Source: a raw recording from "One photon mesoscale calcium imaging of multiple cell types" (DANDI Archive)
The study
A collection of dual-wavelength widefield recordings of mouse dorsal cortex with GCaMP6 in excitatory neurons (awake or anaesthetised) or in PV, SOM or VIP inhibitory interneurons (awake), so that cortex-wide activity can be compared across brain states and cell types.

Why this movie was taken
It is one recording of many, from awake mouse SOM15, with GCaMP6 in somatostatin (SOM) interneurons. No stimulus or behaviour is recorded. Both hemispheres are seen from above, front at the top. Left: 470 nm fluorescence, vessels dark. Right: 470 nm minus 395 nm dF/F, each against the pixel's median in this clip, so brighter means more calcium than that median; grey scale -4.4% (black) to +22.9% (white). The signal is pooled; single cells are not resolved. Each wavelength was taken at 10 Hz; three raw frames are averaged per movie frame (0.3 s), 200 frames, 0 to 59.7 s, an excerpt of run 4, part 2. The right panel is smoothed, with dim and saturated pixels damped; no motion or bleaching correction. Vessel-shaped changes and flicker outside the brain are residual blood or movement signals. The spatial scale is not reliably recorded; the picture may be mirrored.

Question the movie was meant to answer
How does pooled SOM interneuron calcium vary over time and across the dorsal cortex in an awake mouse, and how do the two hemispheres compare?

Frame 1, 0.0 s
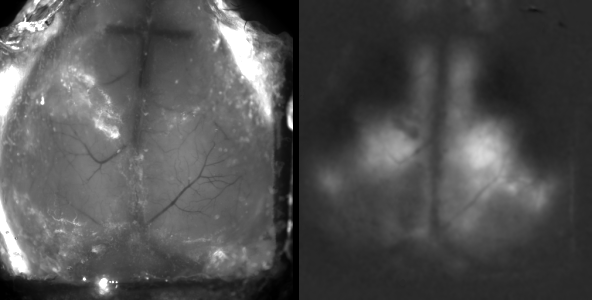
Somatostatin interneurons are GABAergic cells, many of them Martinotti cells, which send axons to layer 1 and inhibit the distal dendrites of pyramidal neurons. Local pyramidal cells drive them through facilitating synapses, VIP interneurons inhibit them, and neuromodulators such as acetylcholine can excite them, so their activity follows both local firing and behavioural state. GCaMP6 here reports their pooled calcium, probably weighted toward superficial dendrites and axons. With no stimulus, the recording asks how this inhibitory population varies spontaneously across the two hemispheres, which are linked by the callosum and share subcortical inputs.

The clip opens with the SOM population already active, in a regional and broadly bilateral pattern. Calcium is well above its median in paired mid-cortical patches, probably limb and trunk somatosensory to anterior parietal cortex, with weaker paired bands along the anterior midline, probably medial motor cortex, and smaller posterolateral foci. Anterolateral cortex sits near or slightly below its median, so this is not a uniform rise. The patch is stronger in the hemisphere with the large branching vein; bright, uneven tissue near its partner may contribute to that difference. The pattern could accompany limb or body movement, but behaviour was not recorded, and one frame cannot show whether activity is rising or falling.

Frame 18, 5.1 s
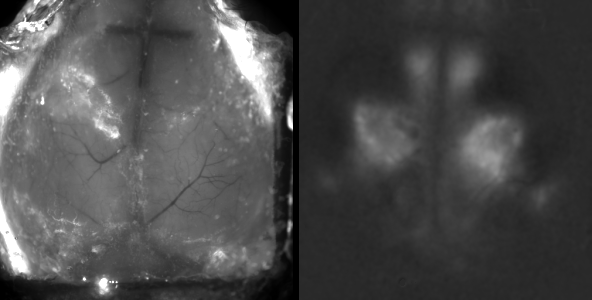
The SOM population goes through a second surge and then reorganises, rather than simply fading. After a dip near 0.6 s, calcium in the paired somatosensory-parietal patches roughly doubles over about 2 s, peaking near 2.7 s in the small-vein hemisphere and 3.0 s in its partner, with the medial bands rising too. The near-synchronous onset fits shared thalamic, callosal or neuromodulatory drive. The large-vein patch saturates the display, so its flat top hides the true course: raw fluorescence suggests a peak near 28%, against 17% opposite, already easing by 3.3 s. The small-vein patch still falls sooner and more steeply, so local excitation probably outlasts the common input on the large-vein side by a fraction of a second. GCaMP6 decay makes both declines look slower than the underlying firing.

By 5.1 s, medial posterior cortex, probably retrosplenial, has returned close to its median. The remaining patches are more equal, the small-vein one reaches well anterolaterally, and two discrete frontal foci, probably secondary motor cortex, have emerged from the bands, strongest at 4.8 s. This could mark a change in movement. The one-sided posterior midline focus at the peak lies beside the venous sinus and brightens in the blood-volume reference too, so it is probably blood or motion rather than calcium.

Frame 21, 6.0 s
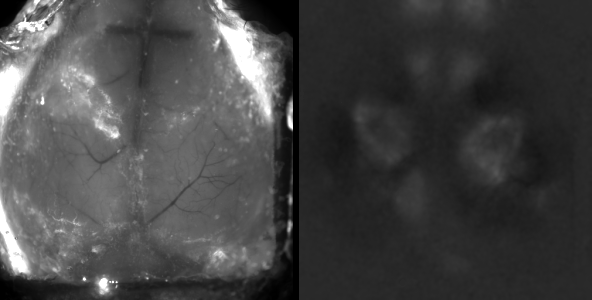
The SOM population's somatosensory-frontal surge now collapses on both sides together, while weaker activity appears elsewhere. Calcium in the paired somatosensory-parietal patches and frontal foci falls most of the way to its median within 0.9 s. Such a shared offset fits withdrawal of common excitatory drive, perhaps as a movement ends; SOM firing probably dropped earlier, since GCaMP6 decay lags it. The patch centres fade before their margins, leaving partial rings in both hemispheres. The blood-volume reference dims here by 1 to 2%, but about equally in centre and margin, so delayed blood volume does not readily explain the hollow centres; drive probably persists at the edges.

Meanwhile paired foci strengthen at the extreme front, beyond the transverse vessel. They are probably in the olfactory bulbs, which contain SOM interneurons (PMC3720950), and could accompany sniffing. A medial posterior focus, probably retrosplenial or medial parietal, also grows from 5.7 s in the small-vein hemisphere, without a clear partner. Its broad, non-vascular shape favours local neural activity, so posterior SOM recruitment need not be bilateral.

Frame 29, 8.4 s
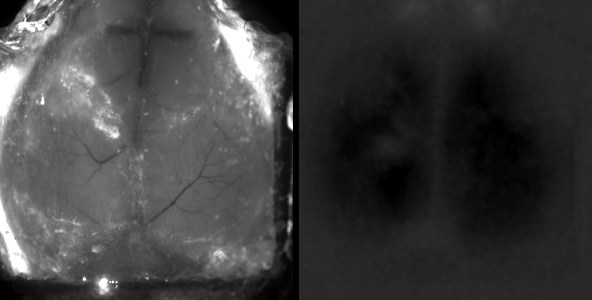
The SOM population moves from a patterned surge into a cortex-wide low. The last ring-like remnants and the posteromedial focus fade by 6.9 s, and calcium then sinks below its median across most of both hemispheres, deepening and spreading through 8.4 s. The low includes cortex outside the former patches, so a loss of shared drive, such as lower arousal-related input or less local pyramidal firing, fits better than separate regional offsets. The blood-volume reference is by now close to its own median, so the fall is mainly in GCaMP6 fluorescence itself. It still cannot be read as silenced firing, because zero here is a median rather than a resting level.

The hemispheres still differ. In the small-vein hemisphere, a weak focus near the centre of the former somatosensory-parietal patch stays close to its median, probably through residual local drive, in front of posterior cortex that becomes especially low. The large-vein hemisphere falls more evenly. The putative olfactory-bulb foci fade, then return faintly by 8.1 to 8.4 s while cortex stays low, suggesting partly independent drive.

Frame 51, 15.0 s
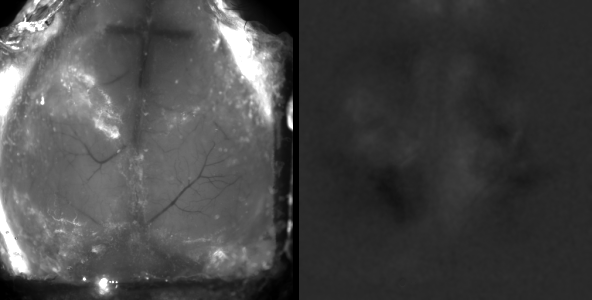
The SOM population leaves the cortex-wide low region by region rather than in one rebound. By 9.6 to 10.5 s the low has shrunk toward the large-vein somatosensory-parietal core and, in the small-vein hemisphere, toward the posterior edge of the core and the cortex behind it. Both persist through 13.8 s despite a partial easing near 12.0 s. Part of this low may simply be rest, since zero is a median and not a silent baseline. The putative olfactory-bulb foci strengthen around 9.6 to 10.5 s, then fade while the cores stay low, supporting separate drive.

At 13.8 s anterolateral cortex rises on both sides, broadly in the small-vein hemisphere but as two foci in the other. These are probably frontal motor and face or whisker areas, perhaps recruited by facial movement. By 15.0 s the cores have largely recovered within about 1.2 s, suggesting shared drive has returned. Recovery is unequal: medial posterior cortex, probably retrosplenial, rises mainly in the large-vein hemisphere, while posterior cortex in its partner stays low, reversing the posteromedial bias at 6.0 s.

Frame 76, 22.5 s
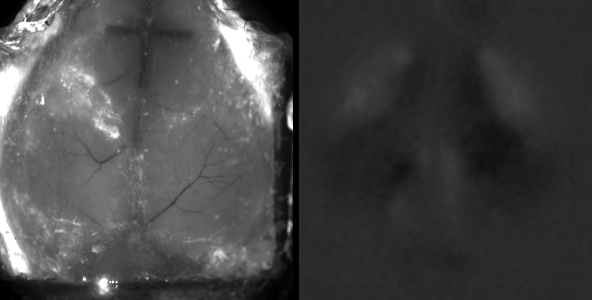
The SOM population switches between different regional combinations, while its somatosensory-parietal cores stay mostly low. The recovery at 15.0 s was brief: by 16.2 s much of both hemispheres is again below its median, so shared drive had not lastingly returned.

At 17.4 s, paired frontal foci and a lateral focus in the large-vein hemisphere stand out, with only a faint lateral partner opposite. These may be whisker motor and barrel areas, which are reciprocally connected, so one-sided whisker movement or touch is possible. They largely fade by 18.6 s. Around 20.1 s, medial bands, weak posterolateral foci and medial posterior cortex, probably retrosplenial, rise together. The posterior part, stronger in the large-vein hemisphere, outlasts the bands to 21.3 s. The putative bulb foci come and go alongside.

Nearly symmetrical anterolateral bands, probably frontal and orofacial motor-sensory cortex, then appear as at 13.8 s; they are strongest near 21.9 s and still present at 22.5 s. Their recurrence without the cores suggests separately recruited networks, not one global SOM signal. The cores' low is less certain: around 21 to 22.5 s their raw fluorescence is at or above its median, and they look low only after a brightened blood-volume reference is subtracted.

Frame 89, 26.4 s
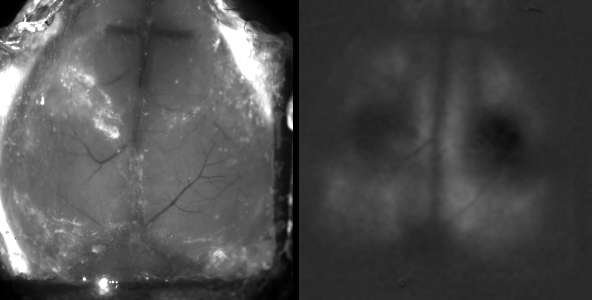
The SOM population shifts its activity from frontal to posterior and midline cortex, passing around the quiet somatosensory-parietal cores. The anterolateral bands fade by 23.1 s, then rebuild from 23.4 to 23.7 s into strong paired frontal foci with lateral tails, probably motor and orofacial cortex, near their strongest at 25.5 to 25.8 s. Posterior foci, probably visual or posterior parietal cortex, appear first in the small-vein hemisphere, then on both sides, and broaden by 25.8 s.

At 26.4 s the frontal foci have dropped to under half while medial bands and posterior cortex have risen, with posteromedial calcium now about twice as high in the large-vein hemisphere. This takes about 2 s, far slower than axonal conduction, and skips the cores, so it is probably sequential recruitment of linked networks, perhaps during movement or an arousal change, rather than a continuous travelling wave. The cores show no matching recruitment, but their low need not mean inhibition: raw fluorescence there stays near or slightly above its median, and the subtracted reference is bright, as if blood volume had fallen. Vessel outlines sharpen at 26.4 s, so blood may contribute to the midline pattern.

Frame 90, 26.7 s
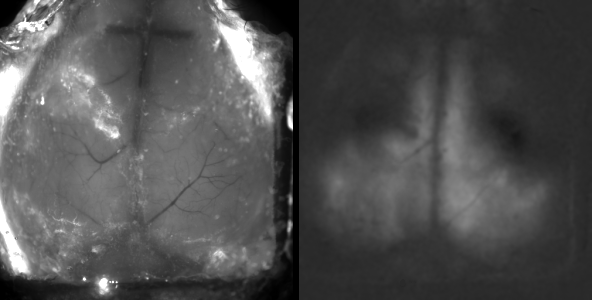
The SOM population's shift toward the back becomes a strong, nearly simultaneous bilateral recruitment. Within 0.3 s, calcium elevation grows by roughly half to four-fifths over much of posterior cortex, probably visual, posterior parietal and retrosplenial, and by about half along the medial bands. The frontal foci fade almost to their median, so the drive is selective rather than a uniform arousal rise. In other mouse studies, medial frontal, retrosplenial and visual areas are strongly interconnected; shared thalamic or neuromodulatory input could ignite that network and excite SOM cells through local pyramidal firing. The speed and breadth make blood volume an unlikely main cause, strengthening a neural reading of the midline rise at 26.4 s, although vessel-edged detail may still include residual blood signal.

The somatosensory-parietal cores are now eroded from behind. In the small-vein hemisphere, activity fills the posterior part and forms a focus at the posteromedial edge; the large-vein core keeps a deeper lateral remnant, suggesting drive reaches it later or more weakly.

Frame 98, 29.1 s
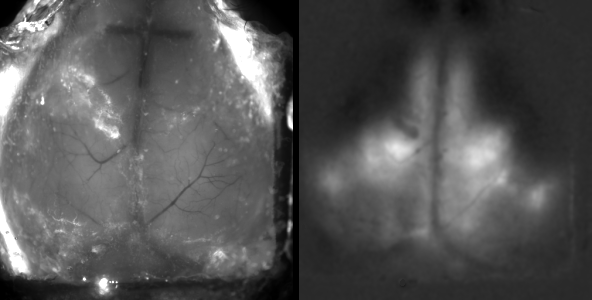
The SOM population now re-engages its somatosensory-parietal cores, ending their long low. Recruitment has two stages. By 27.0 s the focus in the small-vein hemisphere reaches about 11%, then holds nearly steady through 28.2 s, while its partner rises more modestly, to 8 to 9%. Between 28.2 and 29.1 s both cores surge, the large-vein core nearly doubling to draw level and the small-vein one spreading laterally. This fits local excitation that leads on one side, followed by shared thalamic or callosal drive to limb and trunk cortex, perhaps at movement onset. The bright tissue's damped edge distorts the small-vein focus, so its exact shape is uncertain.

Posterior cortex sags only slightly to 28.5 s and then recovers, the medial bands strengthen, and paired posterolateral foci sharpen, possibly in barrel or higher visual cortex. Anterolateral cortex alone stays below its median on both sides, so the wider network joins the cores while this region is left out. Reduced local pyramidal drive or VIP inhibition could lower SOM calcium there. The new posterior midline streak beside the sinus also brightens in the blood-volume reference, so it is probably vascular or motion-related.

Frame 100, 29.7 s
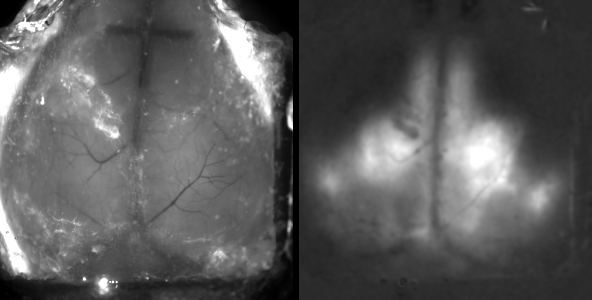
The somatosensory-parietal surge now becomes stronger in the large-vein hemisphere, after the two sides had drawn level at 29.1 s. Within 0.6 s, SOM calcium in the large-vein core climbs to the top of the display range, with raw fluorescence suggesting about 24%, and spreads posterolaterally to a bright edge focus beside the vein's branches. The small-vein core mainly gains a second, lateral focus by 29.4 s, while its original medial focus changes much less, near 19%. Both cores are therefore still being driven, but local pyramidal recruitment probably differs, perhaps because limb or trunk input is asymmetric; the damped bright tissue may also understate the small-vein core.

The surge is broad. The posterolateral foci gain about 40 to 50% on both sides, the medial bands about a fifth, medial posterior cortex strengthens mainly in the large-vein hemisphere, and even anterolateral cortex rises back to around its median. A shared arousal-like drive could lift all of these, but the very unequal gains mean that regional circuits weight it. Because GCaMP6 integrates recent firing, the continued climb need not mean that spike rates are still accelerating.

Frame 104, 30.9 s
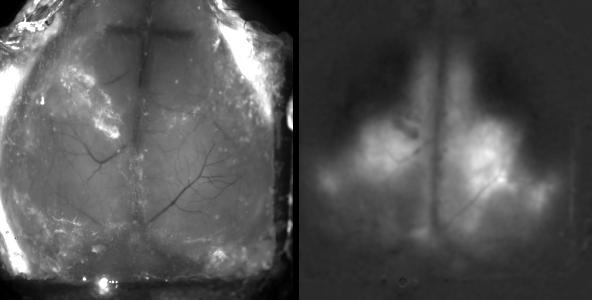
The SOM surge has peaked and is now subsiding, with the large-vein hemisphere turning over last. Calcium in its somatosensory-parietal core is still high and spreads slightly at 30.0 s, while the small-vein core is already slipping; both have fallen clearly by 30.9 s. As in the surge near 2.7 to 3.0 s, local pyramidal drive probably outlasts the shared input on the large-vein side, though only by about 0.3 s. Both cores remain well above their median, and they decline more gently than in the collapse by 6.0 s, so drive is probably weakening rather than being withdrawn.

The focus beside the vein's branches barely fades and becomes one of the strongest sites, suggesting sustained local input, though the adjoining vessel may sharpen its edge. Posterior cortex and the posterolateral foci weaken, proportionally more in the small-vein hemisphere. Anterolateral cortex slips from around its median to below it as the cores decline, so its low does not simply mirror their activity; loss of drive shared with the rest of the network could explain it. The posterior midline streak almost disappears and returns within 0.9 s, supporting a vascular or motion origin.

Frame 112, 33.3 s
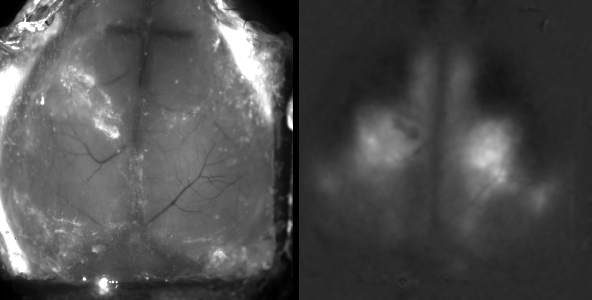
The SOM population's decline is interrupted: the large-vein somatosensory-parietal core rises again before activity contracts toward both cores. From 31.2 s calcium climbs there by a few per cent to a second, lower peak of about 22% around 32.1 to 32.4 s, centred in the core's main body. The focus beside the vein's branches weakens by a third meanwhile, so this is a new local recruitment, probably pyramidal firing in part of the limb or trunk map, rather than slow GCaMP6 decay. The small-vein core rises only slightly, around 31.2 to 31.5 s, so any callosal or shared thalamic input again engages the hemispheres unequally.

Medial posterior cortex, probably retrosplenial and medial parietal, declines steadily on the large-vein side from 31.2 s, even while the core is rising, and falls fastest between 32.4 and 33.3 s; the medial bands and posterolateral foci ebb with it. Both cores then dim too but remain clearly elevated, the small-vein one around a lateral focus. Broader network drive is probably fading before local somatosensory drive. Anterolateral cortex stays near or below its median, apart from a slight late rise beside the small-vein core.

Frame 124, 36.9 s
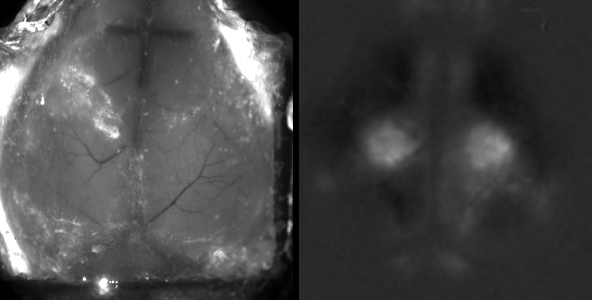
The SOM population re-forms its frontal-somatosensory network, and the cores then surge again before activity contracts to them alone. At 33.9 s a posteromedial wedge, probably retrosplenial or medial parietal, briefly rises in the small-vein hemisphere only. At 34.5 to 34.8 s, paired frontal foci, probably secondary motor cortex, peak, with a strong anterolateral extension of the small-vein core and a weaker one opposite, as at 4.8 to 5.1 s. This suggests a recurring sensorimotor network, perhaps engaged by limb movement.

The somatosensory-parietal cores, only about 10% at 34.5 s, follow: the small-vein core climbs to 14% by 35.1 to 35.4 s and the large-vein core to 17% by 35.7 s, with medial posterior cortex and the posterolateral foci rising too while the frontal foci fade. Frontal recruitment therefore leads, so motor-cortical input or movement-evoked sensation could drive the cores. Both then fall, and by 36.9 s two nearly equal patches of about 9% remain. Anterolateral cortex has sunk below its median, as has a medial posterior strip in the small-vein hemisphere, fitting withdrawn drive. Faint posterior foci near the sinuses may be vascular.

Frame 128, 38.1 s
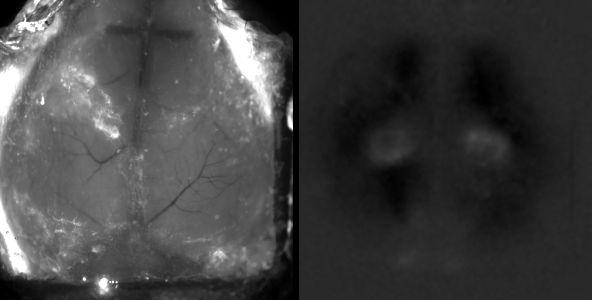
The local drive that kept the SOM population's somatosensory-parietal cores active is now withdrawn on both sides together. Calcium falls smoothly in both cores, losing about a quarter of its elevation by 37.2 s and around nine-tenths by 38.1 s. This shared, steady decline fits loss of common sensory or thalamic input, with SOM firing probably already low and GCaMP6 clearance shaping much of the tail.

As at 6.0 s, the core centres fade before their margins, so this offset pattern recurs. The small-vein core keeps mainly a posterior rim, the large-vein core an anterior-to-lateral arc. The blood-volume reference is about equal in centre and margin and back near its median by 38.1 s, so delayed blood volume is an unlikely cause; lingering local drive at unequal edges fits better.

The surrounding network disengages too: the medial bands cross their median near 37.2 s and sink about 2% below it, and the anterolateral lows deepen. The posterior low is darkest in a medial strip of the small-vein hemisphere but now also appears opposite, suggesting a return toward the cortex-wide low of 8.4 s.

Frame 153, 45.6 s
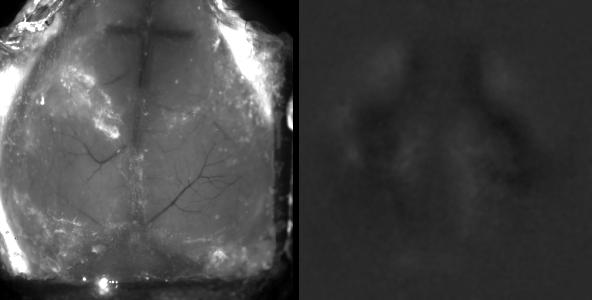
The SOM population enters a second cortex-wide low, then leaves it from the front, much as it did after 8.4 s. By 39.3 s the somatosensory-parietal cores have lost all their elevation, and calcium is below its median across most of both hemispheres. The low is darkest just behind and medial to the small-vein core through about 42 s, and in the large-vein core from about 41 s. The putative bulbs also dip this time, so their drive is not always separate.

Anterolateral bands, probably motor and orofacial cortex, appear faintly at 40.8 s and by 42.0 s more strongly in the small-vein hemisphere, and are prominent on both sides by 43.2 to 44.4 s while the cores stay low. This recurrence strengthens the case for a separately recruited network, perhaps engaged by facial movement. At 45.0 s a rounded posteromedial focus appears in the small-vein hemisphere, and by 45.3 s medial parietal cortex and the inner core margins of both hemispheres have recovered to around their median or slightly above, as the bands weaken. The small-vein focus has gone by 45.6 s, and a lateral low remains, especially in the large-vein hemisphere. Drive is probably shifting medially and backward, as near 26 s, but more weakly.

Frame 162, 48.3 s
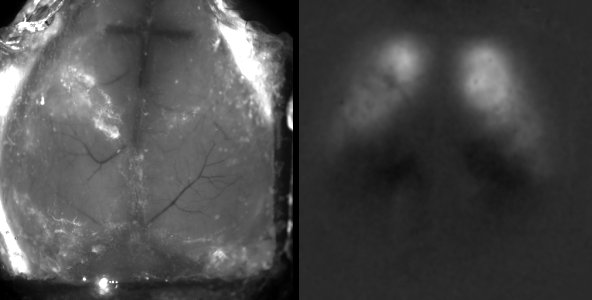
The SOM population's anterolateral network re-ignites instead of handing activity backward, so the medial and posterior shift suggested at 45.6 s did not develop. Paired frontal bands, probably motor and orofacial cortex, rise together by 46.2 to 46.5 s, ease slightly and hold until 47.7 s, then climb within 0.6 s to 9 to 12% at 48.3 s, about 1.7 times their earlier peak, the medial bands rising a little too. This stepwise build-up suggests repeated bouts of local pyramidal firing, perhaps with licking, whisking or other facial movement, summed by slow GCaMP6 decay. The near-synchronous rise again fits callosal or shared thalamic drive. The large-vein side leads in strength, but the damped bright tissue and a vessel cut into its partner's band.

The somatosensory-parietal cores stay low, and medial parietal cortex loses its brief recovery. The low is deepest posteromedially in the small-vein hemisphere at 46.5 s, then becomes more symmetrical. It deepens as the frontal bands first rise, which could mean opposing drive or VIP inhibition, but the cores do not sink further during the larger frontal climb, so any opposition is weak. The blood-volume reference changes little here.

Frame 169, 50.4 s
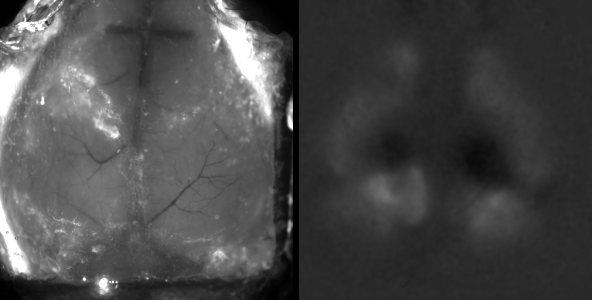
The SOM population now makes the front-to-back shift that was absent at 48.3 s, repeating the order seen around 23 to 26 s. Posterior calcium appears faintly at 48.9 s and clearly by 49.2 s, first in the small-vein hemisphere as a lateral focus and a medial strip, probably posterior parietal or visual cortex and retrosplenial cortex. The large-vein partner stays weak until 49.8 s, then grows into a broad patch by 50.4 s. This second small-vein lead suggests a recurring bias in local pyramidal drive, with callosal or shared thalamic input probably engaging the other side later.

The frontal bands ease slowly, then lose most of their elevation together between 49.8 and 50.4 s. Posterior recruitment therefore begins before frontal drive collapses, so the networks overlap and frontal offset cannot be the trigger. The somatosensory-parietal cores stay low between them, most deeply in the large-vein hemisphere, again favouring sequential recruitment over a continuous wave.

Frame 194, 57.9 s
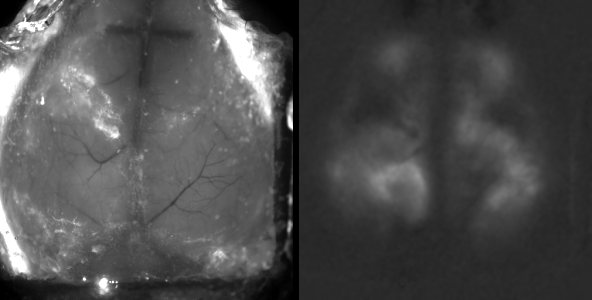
The SOM population drops into a brief, widespread low, then recruits its networks one after another until frontal, somatosensory and posterior cortex are active together. Before the low, posterior activity passes to the large-vein hemisphere, which overtakes its partner by 51.0 s; the small-vein patch is nearly gone by 51.6 s, and by 52.8 s the medial bands are also below their median, with only weak anterolateral activity left.

At 54.0 s a horseshoe-shaped posteromedial focus, probably retrosplenial and parietal or visual cortex, stands out in the small-vein hemisphere, then is largely gone by 54.6 s. It has no clear partner and no strong frontal prelude, so posterior recruitment need not follow frontal activity or spread across the callosum. Its closely matching shape at 56.7 s suggests a recurring local circuit. The blood-volume reference dims at this site after 54.0 s and again, more strongly, by 57.9 s. That fits local hyperaemia following activity, but by 57.9 s most of the corrected height at the medial limb depends on this subtraction.

Paired frontal foci dominate at 55.5 s. By 56.7 s the horseshoe has returned and the somatosensory-parietal cores have left their long low on both sides, suggesting broader shared drive, perhaps with movement or arousal. By 57.9 s frontal activity wanes while the large-vein side forms an arc reaching posterolaterally, so common drive still meets different local circuits.

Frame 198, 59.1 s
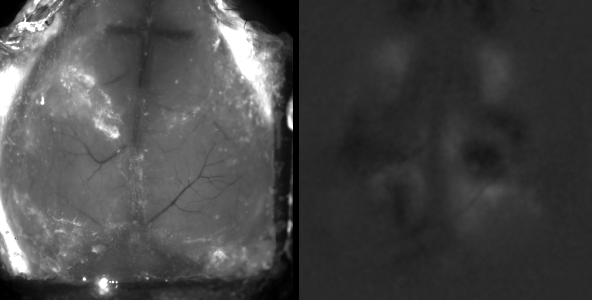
The SOM population loses the broad drive that joined its networks at 57.9 s, and frontal cortex again separates from the rest. The somatosensory-parietal cores hold at 58.2 s, while the frontal foci are already fading. Calcium then drops sharply in both cores by 58.5 s and keeps falling, a shared offset fitting loss of common thalamic or neuromodulatory input. Weak frontal foci return by 58.8 s, again suggesting separate drive.

The large-vein core's centre falls from about 4% to below its median between 58.2 and 58.8 s, inside a fading arc, resembling the offsets at 6.0 and 38.1 s. Here the blood-volume reference does not dim at the centre, so delayed blood volume does not explain the hole; reduced pyramidal drive or VIP inhibition is plausible. By 59.1 s the reference has brightened there and deepens the corrected low. The small-vein horseshoe nearly disappears by 59.1 s, its centre also low, over a local dimming of the reference that points to raised blood volume after its activity. A posterior focus beside the large vein lingers. The hemispheres thus share the timing of the core offset, but their local circuits shape what remains.

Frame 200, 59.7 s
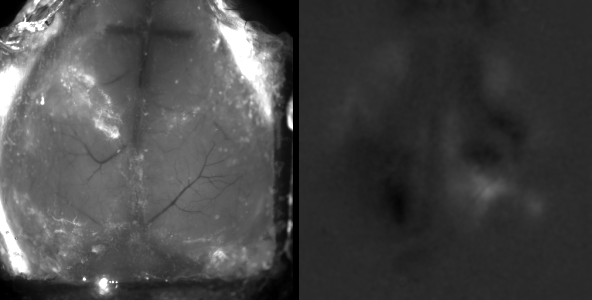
The SOM population ends the clip with posterior activity split between the hemispheres. In the large-vein hemisphere, calcium beside the vein climbs steadily over 0.6 s and a separate posterolateral focus emerges, probably in parietal or higher visual cortex. The small-vein horseshoe disappears over the same interval, and its centre sinks further below its median. The posterior focus that seemed to linger at 59.1 s was therefore being driven anew, probably by one-sided local pyramidal firing. Raw fluorescence rises with it, and the separate lateral focus favours neural activity over vessel-edge artefact. The opposite low is less secure: the blood-volume reference is also dim at that site, as if hyperaemia followed the horseshoe, so incompletely corrected blood may deepen it alongside lost drive.

The frontal foci fade on both sides, so their return was brief. The large-vein core still looks low, but its raw fluorescence is back above its median and the low now depends on a brightened reference. This posterior bias opposes the small-vein lead at 54.0 s, so neither hemisphere consistently dominates: in this clip SOM networks often share timing across the midline, especially frontally and in the cores, while posterior recruitment can be strongly lateralised.

